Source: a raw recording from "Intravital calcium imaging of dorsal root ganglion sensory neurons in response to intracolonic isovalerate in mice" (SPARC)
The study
The authors image the exposed L6 dorsal root ganglion of live, isoflurane-anaesthetised NaV1.8-GCaMP6s mice at baseline and after isovalerate (200 µM) is given into the colon by a rectal catheter. In a separate group, alosetron, a 5-HT3 receptor antagonist, is given 10 minutes before isovalerate.

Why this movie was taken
It is one of many recordings collected to compare sensory neuron activity in males and females, with and without alosetron. This mouse is in the alosetron plus isovalerate group and has other files too. Which protocol step this file covers, and when or whether an enema is given during it, is not recorded. Single-panel confocal view; grey is GCaMP6s in NaV1.8 neurons, brighter when calcium rises. 435 frames, about 1 s apart, 0 to about 441 s; 1.66 µm per pixel, 512 by 512 pixels. Lightly smoothed, gamma 0.7, one contrast for the whole movie, so brightness cannot be compared between movies. Movement is not corrected, so shifts in position or focus can look like brightness changes. The recording was not chosen for what it shows and may be uneventful.

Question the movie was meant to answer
Does calcium in the ganglion's neurons change during this recording, and if so in which cells, when and for how long?

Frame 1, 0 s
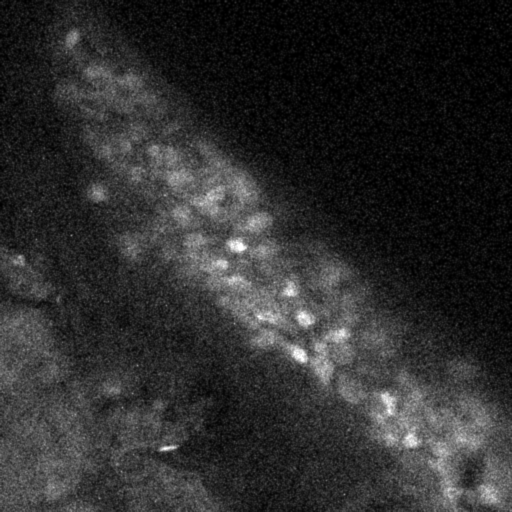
The L6 dorsal root ganglion houses the cell bodies of sensory neurons, each sending one axon branch to peripheral tissue and another to the spinal cord. GCaMP6s here reports calcium in the NaV1.8 lineage, mostly nociceptors, and only a minority of L6 neurons are expected to supply the colon. When such a neuron fires, spikes reaching the soma open voltage-gated calcium channels, so its cell body should brighten within about a second and fade over several seconds as calcium is cleared.

In other work, isovalerate, a bacterial fatty acid, makes enterochromaffin cells in the gut lining release serotonin, which excites nearby afferent endings through 5-HT3 channels. Alosetron blocks those channels, so this group asks how much of the response needs that relay. Whether either drug is on board in this file is unknown.

At the start, the ganglion appears as a band of crowded somata, most of them dim, consistent with resting calcium. About ten compact cell bodies, roughly 20–30 µm across, stand out through the middle and one end of the band. They may be firing, or may simply hold more sensor, have higher resting calcium or lie in better focus; one frame cannot tell. Dark gaps probably mark unlabelled neurons or vessels.

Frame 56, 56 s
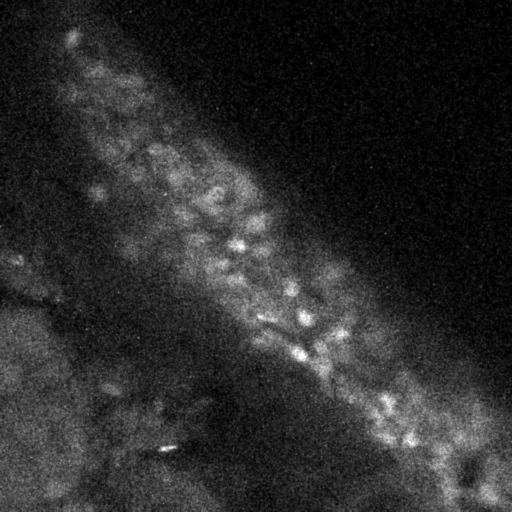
A few of the ganglion's neurons fire once each in this first minute while most stay at rest. A large, dim soma toward the tapering end of the ganglion brightens by nearly half at about 4 s and is back by 8 s. A bright soma in the cluster near the dark gap, at the other end, steps up at 22–24 s by roughly a third and fades by about 31 s. A small soma near the first rises at about 30 s for a few seconds, and a weak rise at 41 s in a mid-ganglion cell is less certain. In each case the cells around it do not follow, so spike-driven calcium entry explains it better than movement. The events are scattered in place and time, as expected from independent, sparse firing.

The somata that stood out at the start are still bright at 56 s, which favours abundant sensor or high resting calcium over single bursts. Not all are steady, though: the brightest mid-ganglion soma loses almost a fifth of its signal over the minute while another bright cell does not change. That could be slow calcium recovery after earlier firing, or a slight change of depth. Nothing here resembles recruitment of colonic afferents, but without a known enema time this says nothing about alosetron.

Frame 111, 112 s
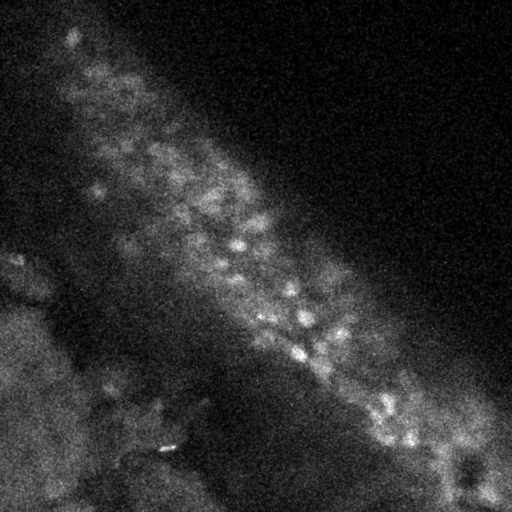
One neuron fires a strong burst during this interval. A soma in the bright cluster near one end of the ganglion, on the mid-ganglion side of the dark gap, is at its usual level until 81 s, jumps within about two seconds to some 50% above it, and then decays to half in about four seconds, reaching near its usual level by 93 s. Its immediate neighbours do not brighten with it, so focus drift is an unlikely cause. The fast rise and slower fall are what spikes opening calcium channels, followed by clearance in the soma, would give. Its peak is partly clipped, so the true rise was larger.

This cell already stood out at rest, so its steady glow left room for a large rise, which fits abundant sensor better than near-maximal firing. Two other cells fire again: the large soma toward the tapering end at about 65 s, and the bright neighbour in the gap-end cluster at 68–75 s, each about as strongly as before. These neurons are therefore repeatedly active, each on its own schedule. Such firing could be spontaneous or driven from any tissue they supply; nothing ties it to the colon, isovalerate or alosetron.

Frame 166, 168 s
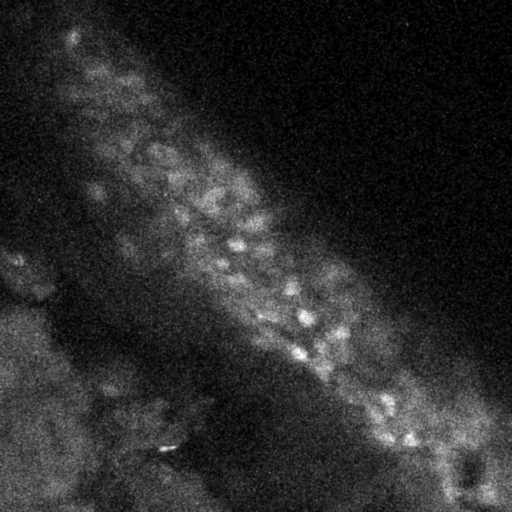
The neuron near the dark gap fires again, and a second, larger neuron joins in shortly afterwards. The gap-end soma jumps by about 40% at 127 s and is back by 134 s, a weaker repeat of its burst at 83 s. That makes it a repeatedly discharging cell. Four seconds later a large mid-ganglion soma, up to about 40 µm across, brightens for one to two seconds; the cells around it hold steady. A small mid-ganglion soma is raised more weakly from about 150 to 156 s, and another rises at about 163 s, both less certain. The short delay between the first two cells may be chance, since they lie far apart and nothing else follows.

Most bright mid-ganglion somata keep nearly the same level, which still fits abundant sensor or high resting calcium. No cell ramps upward steeply enough to suggest injury by the exposure or imaging. The ganglion's flank slowly dims as a whole, as drift out of the focal plane would do. Sparse firing of this kind occurs in unstimulated ganglia in other work (PMC11017743), so it cannot separate baseline from a blocked or weak colonic response.

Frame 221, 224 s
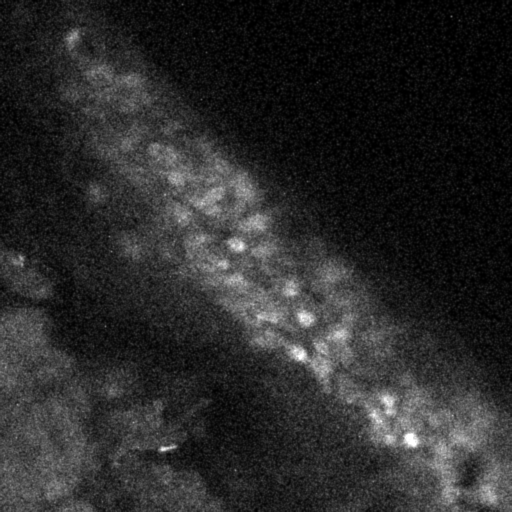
Several neurons become active together, the first grouped activity of the recording. At 175–176 s three somata spread over about 320 µm of the ganglion, two in the mid-ganglion and one in the gap-end cluster, begin to rise within about one second of each other. Each roughly doubles its signal, and all are near rest within about five to seven seconds. Between 180 and 196 s a soma on the ganglion's edge and a compact mid-ganglion soma, overlapping the large one that fired at 131 s, give repeated rises, with weaker ones in one or two more cells. The tissue does not shift and cells between them stay level, so a focus change cannot explain this. Cells so far apart starting together suggests a shared input, such as contraction of an organ they supply, more than coupling between neighbours.

The neuron near the dark gap takes part on its own timing. It fires at 171 s, is back at rest during the three-cell rise, then discharges almost continuously from 180 to about 197 s. It clears by 205 s and fires again from 213 s, with a stronger burst at 219–225 s. Its calcium therefore reflects trains of spikes rather than one long event. Whether the shared input came from the colon cannot be told.

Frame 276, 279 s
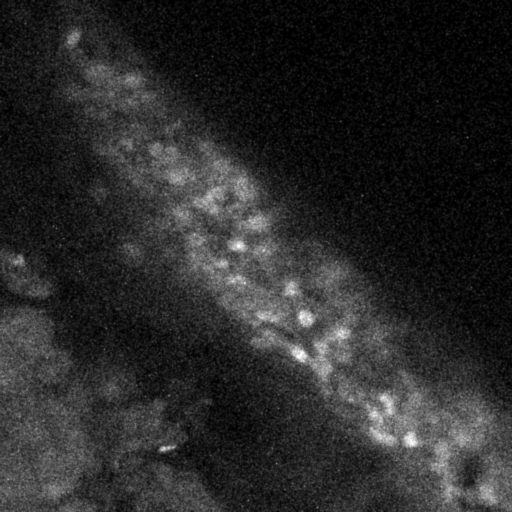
The grouped firing ends, and the neurons return to separate schedules. The large mid-ganglion soma that fired at 131 s fires twice more, at 229 and 261 s. Each rise is fast and largely gone within two to three seconds, and adjacent cells hold steady, so calcium entry during a brief burst fits better than a focus shift. The patch spans about 30 by 50 µm, wider than the compact soma that rose in the same place at 183–196 s. Probably two neurons overlap here, a small one that joined the grouped firing and a large one that fires alone.

The neuron near the dark gap keeps bursting: it reaches rest by about 236 s, fires at 248–251 s and again at 255 s, clears by about 262 s, and fires once more at 275–276 s. It is still decaying at 279 s. Calcium clears between episodes, which argues against a sustained overload from injury. A cell close to it rises alone at 253–254 s, and a few weaker single rises occur elsewhere.

The faint soma on the flank keeps dimming along with the tissue around it, while cells along the opposite stretch of edge near the gap slowly brighten together; a tilt or drift of the ganglion explains both better than calcium. The source of the firing cannot be assigned.

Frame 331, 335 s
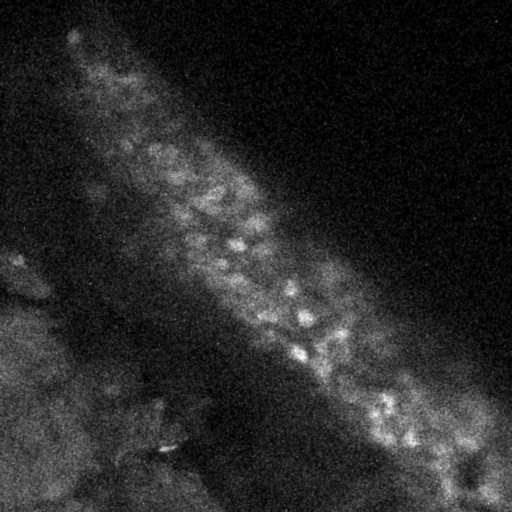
A group of neurons fires almost together, the strongest shared activity so far. From 295 to 301 s at least eight somata rise one after another, from close to the dark gap to well up the mid-ganglion, a spread of about 560 µm. One near the gap, dim until then, climbs to more than three times its resting level and is clipped; it is near rest again by about 309 s. The three somata that rose together at 176 s all take part again, as does the compact mid-ganglion soma that fired at 183–196 s. Cells between them stay level and the tissue does not shift, so this is calcium entry rather than focus.

The neuron near the dark gap stays silent while the others rise, then fires from 304 s, peaks clipped at about 307 s and clears by 317–318 s. Four somata, three of them already active at 295–301 s, give a smaller second round at 313–319 s. Recurrence of the same cells suggests they share an input, perhaps contraction of an organ they supply, an anaesthetised movement or a luminal stimulus. Spread through satellite glia is less likely, since the active cells are far apart with silent ones between. Without the enema time, the group cannot be called colonic. Earlier, a bright soma at the ganglion's edge shows a small rise at 282 s.

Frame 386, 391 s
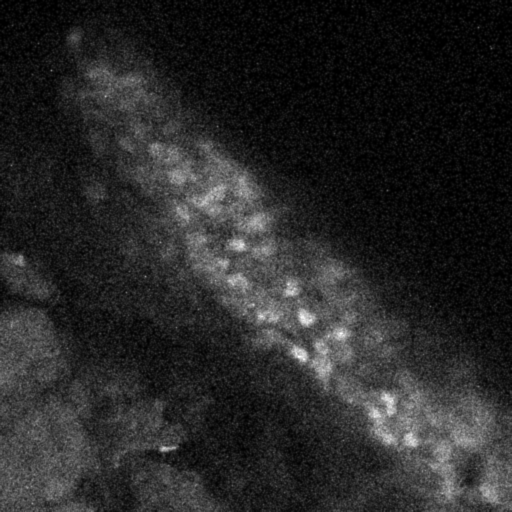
The ganglion falls largely quiet after the grouped firing, with only one or two isolated rises between 335 and 391 s. A mid-ganglion soma that is dim at rest brightens by about a quarter to a third at 356–359 s and is back by 361 s, and a nearby cell rises for a second or two at about 362 s, less certainly. The neuron near the dark gap gives no burst at all, its longest silence since it first fired at 83 s. The cells of the group do not fire together again, so whatever input they shared was transient. Bright mid-ganglion somata remain bright, which still favours abundant sensor or high resting calcium.

As the interval opens, the compact soma at the ganglion's tip loses more than half its brightness within about five seconds, and the tissue around it dims and blurs too. Edge cells near the gap, which had slowly brightened, fall back over the same half minute. The ganglion has therefore probably moved or tilted, rather than many cells clearing calcium at once. The faint flank soma remains far dimmer than at the start, for the same reason. Without the enema timing, this quiet cannot show whether alosetron is blocking anything.

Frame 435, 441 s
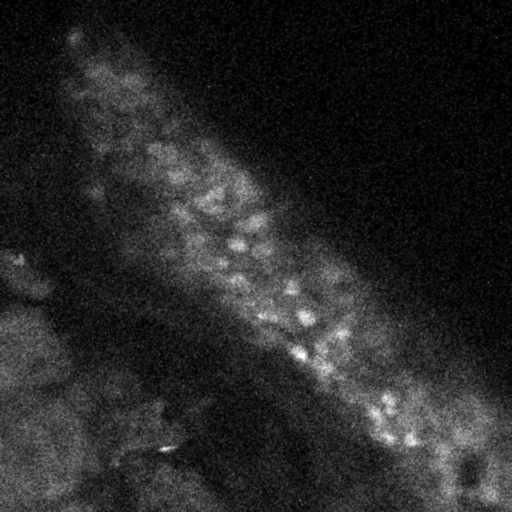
Several neurons fire brief bursts in this last interval, so the quiet before 391 s was only a pause. The soma near the dark gap, the same cell active since 83 s, jumps at 398 s and is back by about 404 s, while the cluster around it holds steady. Then three somata fire within about four seconds: a mid-ganglion soma at 433 s, its brightest neighbour unchanged; a bright soma in the gap-end cluster at 435 s; and the large soma toward the tapering end at 437 s. A fourth is rising in the last two seconds. The gap-end and tapering-end cells had last fired close together too, at 65–75 s, but three cells are too few to show a shared input.

Over the whole recording, one neuron bursts repeatedly and clears its calcium each time, others fire singly, and twice, at 175–196 s and 295–319 s, scattered neurons fire as a group, partly the same cells. Nothing is sustained. That resembles sparse ongoing firing with two brief shared inputs, which could come from gut, bladder or body movement. Without the protocol step or the cells' targets, it cannot be read as a colonic response or as block by alosetron.

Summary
L6 sensory neurons report firing through calcium: spikes reaching the soma open calcium channels, GCaMP6s brightens, and pumps and buffers then clear the load. Most NaV1.8-lineage neurons stayed near their resting level for all 441 s, and about ten somata stayed bright throughout, probably from abundant sensor or high resting calcium.

About two dozen neurons gave at least one brief rise. The busiest, in the cluster near the dark gap, fired at 83, 127 and 171 s, almost continuously from 180 to 197 s, in bursts from 213 to 276 s, strongly at 304–311 s, and after a long silence at 398 s. It cleared its calcium between episodes, often within about 10 s. Other cells fired singly, scattered over the ganglion. Twice, neurons far apart fired as a group: three somata within about one second at 175–176 s, followed by others to 196 s, and at least eight at 295–301 s, with a smaller second round to 319 s. The first three took part both times. Slow dimming along the flank, slow brightening along the edge near the gap and an abrupt loss at the tip from about 334 s were shared by neighbouring tissue, so movement explains them better than calcium.

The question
Answered for calcium, not for its cause. Calcium rises in a minority of cells, mostly for 2–10 s each, as separate events through the recording and as two grouped episodes at about 175–196 and 295–319 s. The grouping is tighter than chance: more cells start together at 295–301 s than when their event times are shuffled, and the tissue does not shift then. Frames about 1 s apart blur the exact order, and the strongest peaks are clipped. The movie cannot show a colonic response or alosetron block, since enema timing, drug state and the cells' targets are unknown. In another file from the same mouse and field, several of the same cells fire, with a cluster within about 25 frames, so this pattern is not special to this file.

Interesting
1. Scattered neurons fire together twice, and some are the same cells. They may share an input, such as gut or bladder contraction, a body movement or a luminal stimulus. I am confident of the grouping, not of its source. Colon and bladder pressure recorded alongside calcium, retrograde tracing from each organ, and blocking the peripheral nerve would separate these. In other work, lidocaine on the nerve silenced spontaneous calcium activity in inflamed mice (PMC11017743).

2. The busiest neuron mostly bursts outside the common rhythm: silent when the three cells rise at 176 s, and last to start at 304 s. It could have its own generator, or answer the same input with a delay. The timing is clear; the reason is a guess. Faster imaging of this cell with nerve block would test it.

3. The mid-ganglion patch probably holds two overlapping neurons. A large footprint brightened alone at 131, 229 and 261 s, and a compact one with the groups at 183–196 and 300 s. Separate timing argues against coupling through satellite glia. Confidence is moderate, because light from different depths mixes. Higher-resolution volume imaging would settle it.

